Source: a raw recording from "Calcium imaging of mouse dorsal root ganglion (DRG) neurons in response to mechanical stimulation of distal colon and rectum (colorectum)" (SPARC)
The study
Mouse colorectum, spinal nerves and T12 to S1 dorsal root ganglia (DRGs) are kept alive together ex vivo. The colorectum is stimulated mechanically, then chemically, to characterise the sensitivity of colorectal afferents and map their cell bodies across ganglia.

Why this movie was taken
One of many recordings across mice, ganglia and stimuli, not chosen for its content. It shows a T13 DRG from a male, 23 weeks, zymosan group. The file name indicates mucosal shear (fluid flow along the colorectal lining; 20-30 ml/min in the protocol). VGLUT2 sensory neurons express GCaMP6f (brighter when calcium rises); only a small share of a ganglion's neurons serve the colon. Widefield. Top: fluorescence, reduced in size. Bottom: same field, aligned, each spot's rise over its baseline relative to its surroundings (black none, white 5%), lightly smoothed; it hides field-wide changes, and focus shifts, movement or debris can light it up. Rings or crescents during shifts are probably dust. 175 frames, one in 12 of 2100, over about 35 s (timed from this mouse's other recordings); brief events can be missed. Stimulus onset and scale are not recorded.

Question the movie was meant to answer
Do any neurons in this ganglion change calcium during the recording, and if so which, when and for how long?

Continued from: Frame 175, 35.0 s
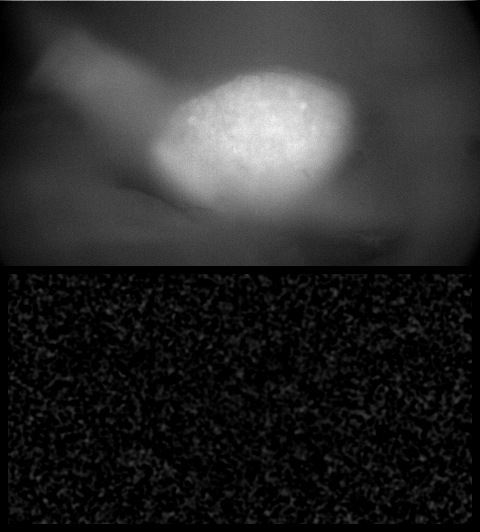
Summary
Spikes invading a sensory neuron's soma open voltage-gated calcium channels. GCaMP6f brightens as calcium enters, then fades as pumps and buffers clear it. Shear could start such spikes in colorectal endings. Its timing is not recorded, but the ganglion shakes from about 4.8 to 26.5 s, as it does over similar spans in other shear recordings, so flow was probably on then.

A few neurons loaded calcium while most of the ganglion stayed quiet. The first small neuron, away from the trunk, was raised at 0.0 s and faded into noise by about 1.4 s. It loaded again from 5.6-5.8 s, reached the 5% ceiling at 8.4 s and stayed there until about 18.5 s, with its load waxing and waning, probably through continued firing. It lost most of this by 21.5 s, reloaded from 22.1 s and was in noise by 27 s, with a slow tail to about 28.5 s.

A second small neuron on the trunk side rose from about 12 s to 4.5% at 14.5 s, cleared by 16.3 s, then rose and fell repeatedly from about 18.7 to 32.6 s. Fainter, probably deep sources pulsed at other times. No soma was clearly active by 35.0 s.

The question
Yes: two neurons changed calcium convincingly. The first was active mainly from 5.6 to 21.5 s and 22.1 to 27 s (clear at 9.3, 14.5 and 24.9 s). The trunk-side neuron was active from about 12 to 16 s and in bursts from 18.7 to 32.6 s (clear at 14.5 and 24.9 s). Both are at baseline at 35.0 s.

The answer is only partial for weaker sources of 1-2%: one toward the middle (near 1.2, 8.3, 10.7, 12.2 and 19.7 s), one near the margin (about 6-9, 12-15 and 18.5-25 s), one toward the opposite margin (21.7-24 s) and one between margin and middle (24.5-28.4 s). They are probably deep somata. The first cell's peak is hidden by the ceiling, and brief events may be missed. Colonic origin and a response to shear are not proven.

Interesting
1. The first neuron began loading within a second of the shaking and cleared around its end; the trunk-side neuron started about seven seconds late and kept bursting for five seconds in still tissue. In a distension recording at this focal level, the trunk-side neuron fired in bursts and the first stayed flat. The first is therefore a candidate mucosal afferent, a class that answers shear but not distension (PMC6513768), though such afferents usually give only brief bursts (PMC6288476). The trunk-side cell may answer several stimuli or burst on its own. I am confident the patterns differ, not why. Repeated shear with logged onset would test this.

2. The first neuron was already raised at 0.0 s, before the shaking. It may fire spontaneously, perhaps because zymosan sensitised it; colonic inflammation raises spontaneous firing in DRG neurons (PMC4602093). I am moderately sure the transient is real and unsure of its cause. Long no-flow recordings in zymosan and control mice, then silencing the peripheral nerve, would show whether and where such firing arises.

3. The first neuron stood out when active but not at 35.0 s, so calcium largely made it conspicuous. Its neighbour stayed bright yet flat, perhaps from high GCaMP6f expression or chronically raised calcium, as in a damaged cell. The contrast is fairly certain, the cause a guess. A calcium-independent reference label and nerve stimulation would separate these.

